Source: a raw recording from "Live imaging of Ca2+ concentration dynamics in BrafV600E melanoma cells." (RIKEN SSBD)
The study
The authors ask what triggers Ca2+ transients in mouse tumour cells, which they use as a proxy for prostaglandin E2 secretion. They image tumours in living mice and cultured melanoma cells with or without the thromboxane A2 receptor (Tbxa2r).

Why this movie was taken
It is the baseline, before any addition, for one of six dishes filmed in sequence as medium and then thromboxane receptor agonists were added. The cells are serum-starved parental BrafV600E mouse melanoma cells expressing GCaMP6s, filmed in wide field at 40x. Left: GCaMP6s in grey (brighter when cytosolic Ca2+ rises), one fixed contrast for the dish, gamma 0.7. Right: dF/F of the same field, black (0) through red and yellow to white (1 or more). F is each pixel's 20th percentile over the movie, background included; field-wide brightness changes were subtracted. Movement and focus shifts also appear in dF/F; a rise lasting the whole movie does not. 19 frames, about 10 s apart (4 s exposure), 0 to 180 s, so brief events can be missed or blurred. Binned 5 x 5 and lightly smoothed; 0.568 µm per pixel.

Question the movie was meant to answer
What does the Ca2+ signal of parental cells do over three minutes with nothing added?

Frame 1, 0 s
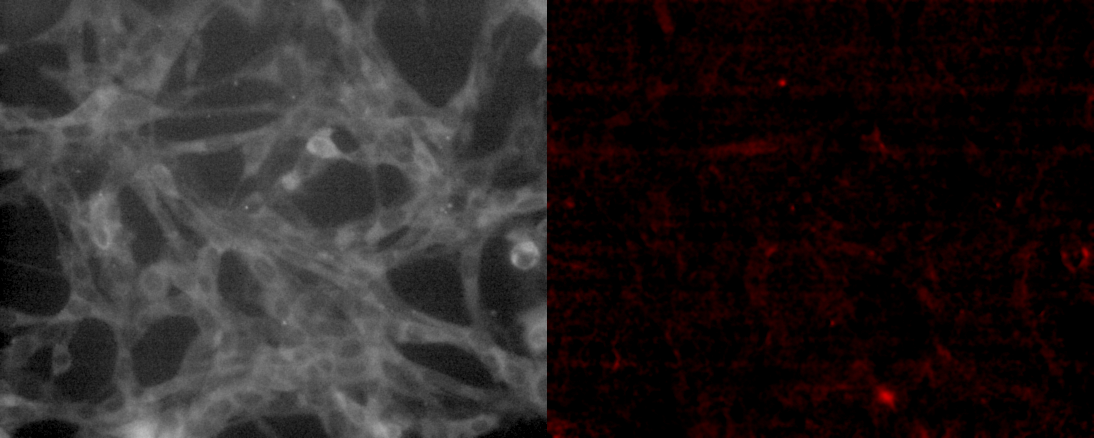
These parental BrafV600E melanoma cells are mostly near resting Ca2+, with at most one or two weak local rises. They have spread into long spindles that overlap in bundles and enclose cell-free gaps. GCaMP6s fills their cytoplasm, and many nuclei stand out as dimmer ovals because the sensor is largely excluded from them.

In cells generally, pumps keep cytosolic Ca2+ near 100 nM by moving it into the ER and out across the plasma membrane. Gq-coupled receptors, including Tbxa2r, raise it through phospholipase C and IP3, which opens ER release channels. Ca2+ can then activate cytosolic phospholipase A2, freeing arachidonic acid for prostaglandin E2 synthesis, hence its use as a proxy. Serum starvation removes many agonists, so this baseline asks what the cells do unprompted, or in response to signals they release themselves.

Against a nearly dark dF/F field, a compact spot in the dense lower bundle and a fainter streak along a slender process could be small Ca2+ elevations; one frame cannot separate a rise from a decay. The rounded cell at the right edge changes mainly along its rim, which suggests movement or focus. Its high raw brightness, like that of the rounded cell beside a central gap, may reflect thickness, sensor level or sustained high Ca2+.

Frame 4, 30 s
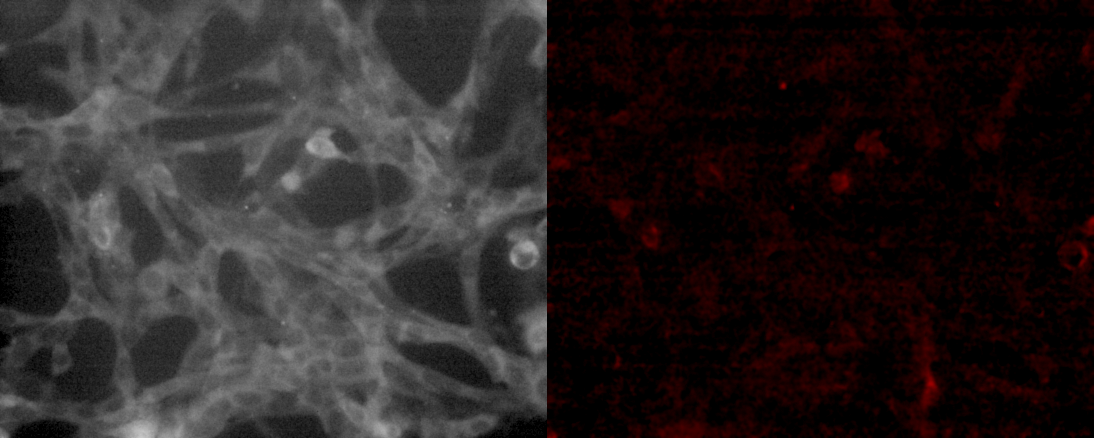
Most cells stay near resting Ca2+, with weak, local activity that does not spread through the network. In the dense lower bundle, the compact spot seen at 0 s had mostly faded by 10 s and was gone by 20 s, so it was probably the tail of a brief rise. About 20 µm away, a fainter patch was present by 10 s and persisted, and now extends as a streak that probably follows one spindle cell.

Brief ER release followed by pump-driven clearance could explain both, but their order does not prove that one triggered the other. A locally released signal or gap-junction coupling could link them, as could independent firing or overlapping parts of one cell.

The small rounded body beside the central gap brightened by 20 s across its full width and remains up, which fits a modest Ca2+ rise, although rounding or a slight focus change could do the same. A site cut off by the right edge, just above the rounded cell, rose more strongly at 20 s and is already weaker; it may be another brief rise, or a cell edging into view. Ring-shaped changes in other rounded cells favour movement or focus. The slender-process signal has faded, consistent with a decaying small rise.

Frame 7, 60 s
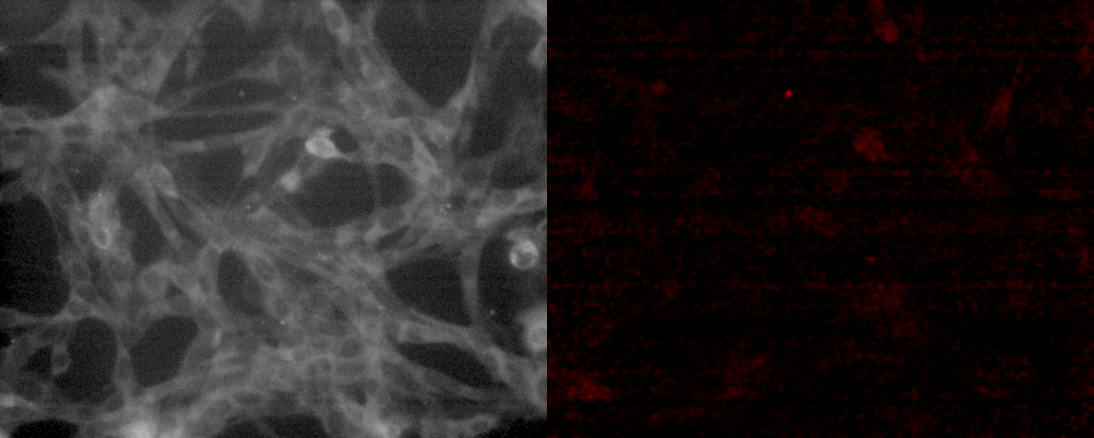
Individual cells keep producing small, brief Ca2+ elevations at separate places, and the culture shows no synchronized response or travelling wave. The streak in the lower bundle had nearly vanished by 40 s, which supports a transient: Ca2+ had been up there for at least 20 s, then fell within about one sampling interval. Pumps returning Ca2+ to the ER and out of the cell probably cleared it.

At 50 s a thin streak with a brighter head lit part of the upper-left bundle. By 60 s the thin part was back near baseline and the head had fallen by about half, so this too is a rise cleared over tens of seconds. Faint signal now lies along a slender process by the upper-right gap, well away from the process raised at 0 s, and in a cell at the top edge. A lower-left patch has persisted since 50 s.

The small rounded body has declined toward baseline while its larger neighbour stays slightly raised, so one shared focus shift is less likely. Scattered timing fits independent, low-level ER release, though weak local signalling remains possible. The sharpest dF/F point is a drifting particle.

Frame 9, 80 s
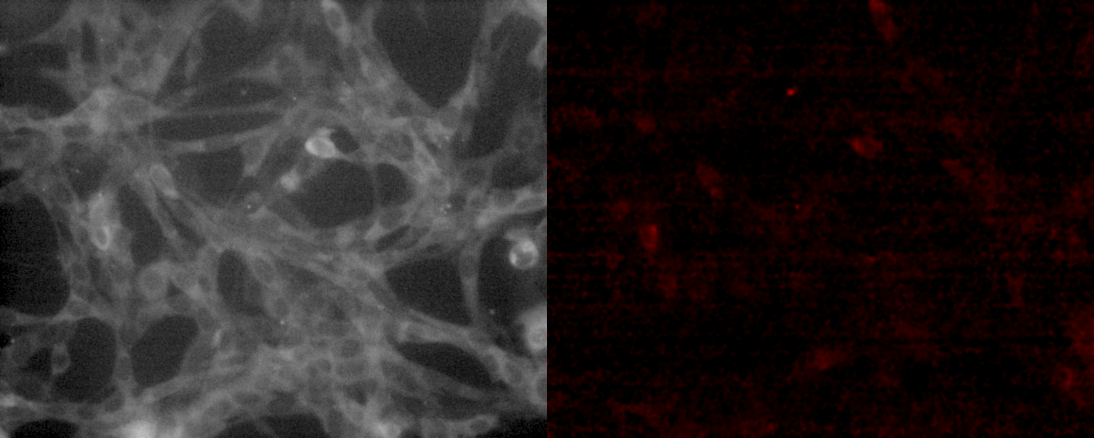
Different cells take over the weak activity while earlier sites recover, so the culture still shows no shared response. Ca2+ has fallen back in the slender process by the upper-right gap and in the lower-left patch: both were still faintly raised at 70 s and are near baseline now, a slower fade than the lower-bundle streak showed.

By 70 s a faint streak had appeared in the upper-left network, ending at an oval cell body. The body is still up at 80 s while the rest of the streak has faded. This could be one cell clearing Ca2+ faster in its thin process, where pumps serve a smaller volume, or two overlapping cells. A small lower-bundle patch has also lasted since 70 s.

The clearest new signal is in the bright elongated cell on the left, which also brightened weakly around 30 s. It could be renewed ER release, but the cell's bright rim makes slight movement a real alternative. The top-edge cell stays weakly raised: the part that lit at 60 s is fading while the part nearest the edge is now brighter. The diffuse rise around the rounded cell at the lower right edge is similarly uncertain.

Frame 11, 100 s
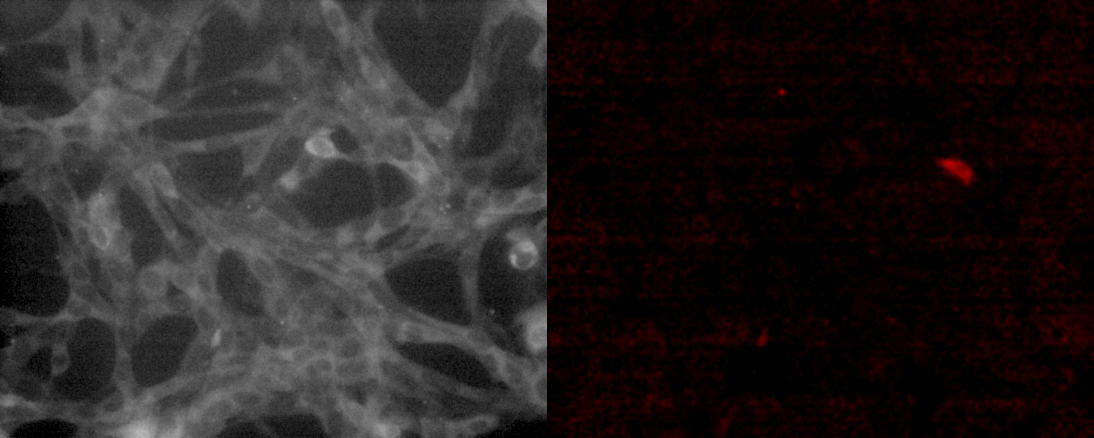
One cell is now producing the clearest Ca2+ rise so far, while the rest of the culture stays near baseline. In this short cell, where the bundle borders the right side of the central gap, GCaMP6s signal had been only faintly raised since about 60 s, became clear at 90 s and is more than twice as strong at 100 s. The body fills fairly evenly and also brightens in the raw signal, favouring cytosolic Ca2+ over movement. A climb across two intervals suggests that release, perhaps with Ca2+ entry, is outpacing the pumps. Background in F makes dF/F understate the rise.

Touching neighbours stay dark, so there is no visible spread; the trigger could be internal or a local signal only this cell answered.

The lower-bundle patch strengthened at 90 s, then vanished by 100 s, fitting a transient of under 40 s. The top-edge cell, oval body and larger rounded cell also dropped by 100 s, but the whole field dimmed by about a tenth, empty gaps included, so most of that shared fall is not Ca2+ clearance. A tiny spindle-shaped body in the lower left is newly raised, but movement could explain it.

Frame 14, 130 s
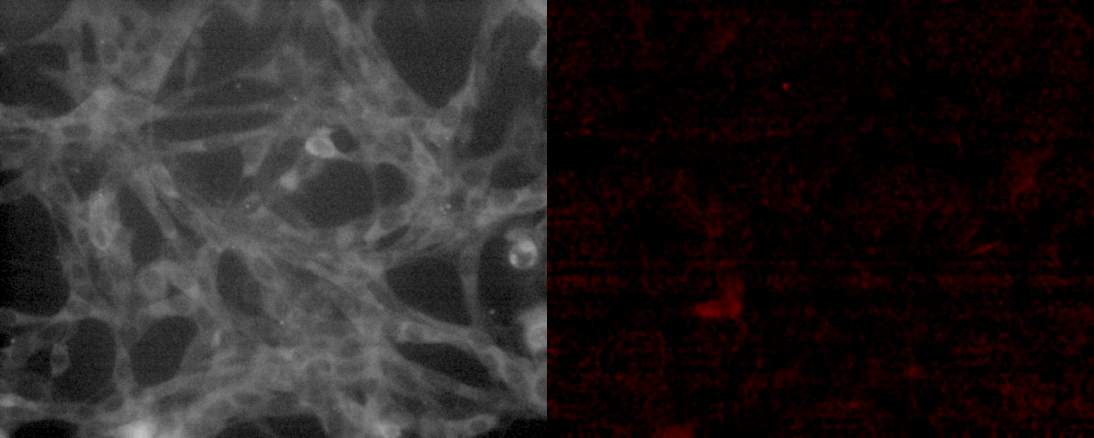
The short cell beside the central gap has completed the clearest Ca2+ transient so far. Its signal climbed to a peak at 110 s, in both dF/F and raw fluorescence, then fell sharply by 120 s and reached near baseline by 130 s. The main rise took about 30 s and recovery at most 20 s, so release or entry probably shut down while SERCA and plasma-membrane pumps cleared the cytosol. GCaMP6s itself loses Ca2+ at about 1 to 5 per second (PMC5138832), so the sensor should not hide this timing.

Its touching neighbours never showed a comparable rise, which weakens the case for coupling or a wave. A compact spot bordering the leftmost gap, far from it, lit at 110 s alone, probably a very brief local rise. By 120 s two other sites had risen: a slender process about 45 µm away, already fading by 130 s, and a curved cell-like area along the upper rim of a lower-left gap, still raised and slightly stronger, which may have flickered weakly at 40 s too. A weak diffuse patch by the right-hand gap may be another. A secreted signal from the short cell could have reached the nearer site, but independent firing fits equally well.

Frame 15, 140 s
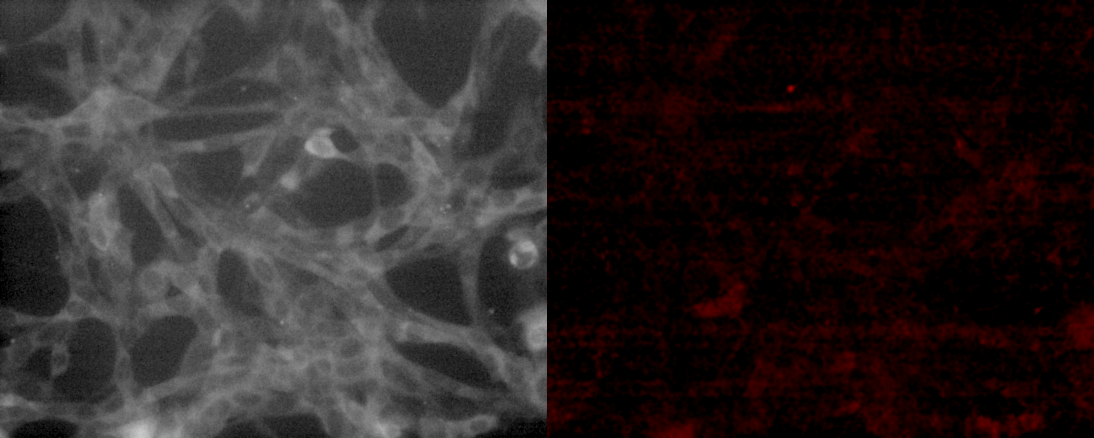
The culture remains in its low-level, unsynchronized state, and no cell repeats the strong transient seen earlier. The slender process that rose by 120 s is now back at baseline, so its elevation was brief, probably cleared quickly by pumps serving a small cytosolic volume. The curved area by the lower-left gap is still raised but weaker, suggesting that it is recovering more slowly, with release or entry perhaps still partly offsetting clearance.

A faint new streak follows a thin process bridging the upper-left gaps. It could be a small Ca2+ rise confined to one process, but a slight sideways shift of so narrow a structure would look similar.

The weak patch by the right-hand gap persists and looks broader, while the rounded cell at the lower right edge and parts of the lower bundle brighten diffusely. The whole field brightened by about a tenth between 130 and 140 s, cell-free gaps included, and that scales up the brightest cells most. Most of this diffuse change is therefore probably lighting, camera or focus rather than Ca2+, and it is not good evidence of spread.

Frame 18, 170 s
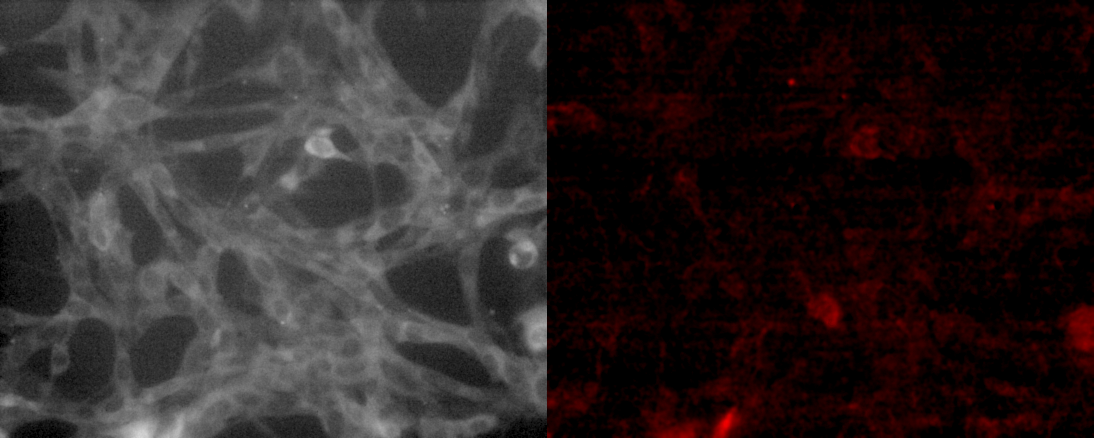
Two new sites now stand out, and the culture still shows no shared response. An oval cell in the lower bundle has been raising its Ca2+ slowly: its signal was faint at 150 s, clear at 160 s and stronger at 170 s. The rise fills the body and reaches faintly into a thin process, favouring a cytosolic increase over movement. As in the short cell earlier, release or entry is probably outpacing the pumps. Most of its surroundings stay quiet, but a patch about 25 µm away has been weakly raised since 160 s, with about half the oval cell's signal.

At the bottom edge, an elongated site beside a very bright cell rose sharply between 160 and 170 s. Rapid ER release could do this, but one frame cannot exclude movement of that cell.

The curved area by the lower-left gap was still slightly raised at 150 s and was back near baseline by 160 s. The rounded cell at the lower right edge keeps brightening across its body, by more than the field as a whole, so a cell-specific change now seems likelier than camera noise, though rounding or focus remains possible. Its counterpart by the central gap changes in a ring, favouring movement or focus.

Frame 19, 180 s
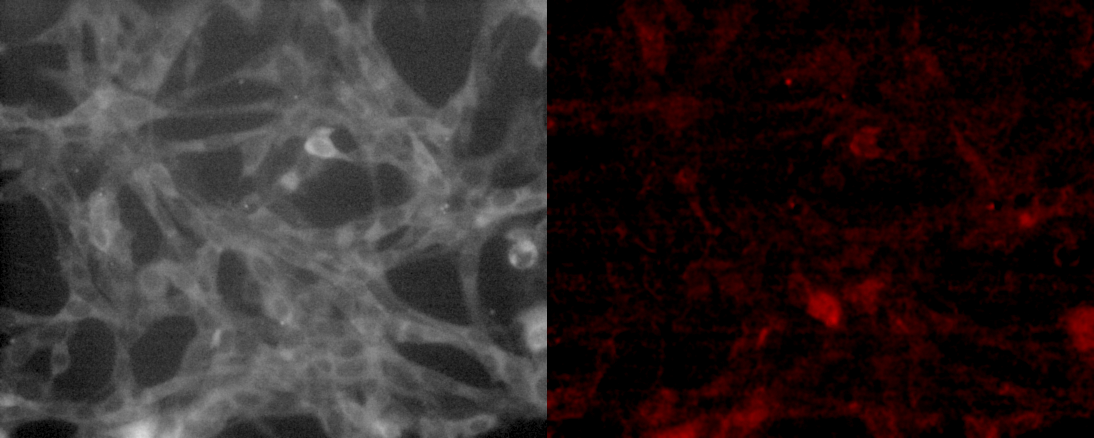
The culture ends its baseline as it began, with scattered, unsynchronized Ca2+ activity, but one cell is still climbing. The oval cell in the lower bundle has strengthened again across its body, so release or entry has outpaced its pumps for about 30 s, and its peak and recovery fall outside the movie. The weaker patch roughly 25 µm away has about doubled since 170 s, so the two are rising together. A secreted signal or coupling could link them, but so could chance, and no wider wave is seen.

The sharp bottom-edge signal has collapsed to a diffuse residue, fitting a brief transient or movement. The tiny spindle-shaped body in the lower left, left of the oval cell, is raised again, as it was at 100 s, so one small cell or process may be firing repeatedly. A compact spot in the right-hand bundle has also strengthened, probably a local Ca2+ rise, though its jump rests on one frame. Much of the faint background glow is field-wide brightening rather than cells responding together.

Unprompted, then, these cells fire sparsely and mostly weakly, and later responses must be judged against that.

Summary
GCaMP6s reports the balance between Ca2+ supply, through ER release or entry, and removal by pumps. In these starved melanoma cells that balance mostly stayed near rest, broken by small rises at scattered sites. A lower-bundle streak was up from about 10 to 30 s and nearly gone by 40 s, and other weak rises came and went between 50 and 80 s. The clearest event was in a short cell beside the central gap: faintly raised from about 60 s, it climbed from 80 s, peaked at 110 s and was near baseline by 130 s, while its touching neighbours stayed quiet. A slender process and a curved area by a lower-left gap were raised by 120 s and back near baseline by 140 and 160 s. An oval cell in the lower bundle climbed from 150 s to the end, with a weaker patch nearby rising from 160 s. No wave or synchronized response appeared. A shared dip at 100 to 110 s and diffuse brightening from 140 s also affected cell-free gaps, so they are mostly optical.

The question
With nothing added, parental cells show sparse, mostly weak and unsynchronized Ca2+ rises lasting roughly 10 to 50 s, so the baseline is low but not silent. The short cell's full transient (near baseline at 50 s, strong at 100 and 110 s, near baseline at 130 s) and the oval cell's rise (150 to 180 s) are the firmest evidence. Two sister baselines also show a few local rises without a wave, whereas a sister dish given 500 nM I-BOP after earlier agonists lights many whole cells within 20 s. The movie answers partly. Overlapping cells, 10 s sampling, and movement or focus changes prevent a reliable event rate, and sustained high Ca2+ is invisible in dF/F. It cannot show whether Tbxa2r drives these events or whether they release prostaglandin E2; in MDCK epithelial cells only about one transient in ten had a detectable prostaglandin E2 effect, with a Ca2+ threshold (PMC10945702).

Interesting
1. The short cell took about 30 s to climb to its peak, after a faint earlier rise, but at most 20 s to recover, and the oval cell also climbed for 30 s. This could be gradual release, sustained entry or unresolved spikes. I am fairly sure of the slow rise, not its cause. Faster imaging, Ca2+-free medium and IP3-receptor block would separate these.

2. The small spindle-shaped body in the lower left was raised at 100 s and again at 180 s, brighter in raw signal both times and near baseline from 130 to 150 s, so one cell may fire repeatedly. Confidence is moderate, since movement could contribute. Longer recordings with a Ca2+-insensitive reference protein would test it.

3. The oval cell and a patch roughly 25 µm away rose almost together, from 150 and 160 s. The difference in onset is one frame, too little to say which came first. Local secretion, coupling or chance could explain this; confidence in a link is low. Test clustering against shuffled event times, with Tbxa2r loss, cyclooxygenase inhibition or gap-junction block.

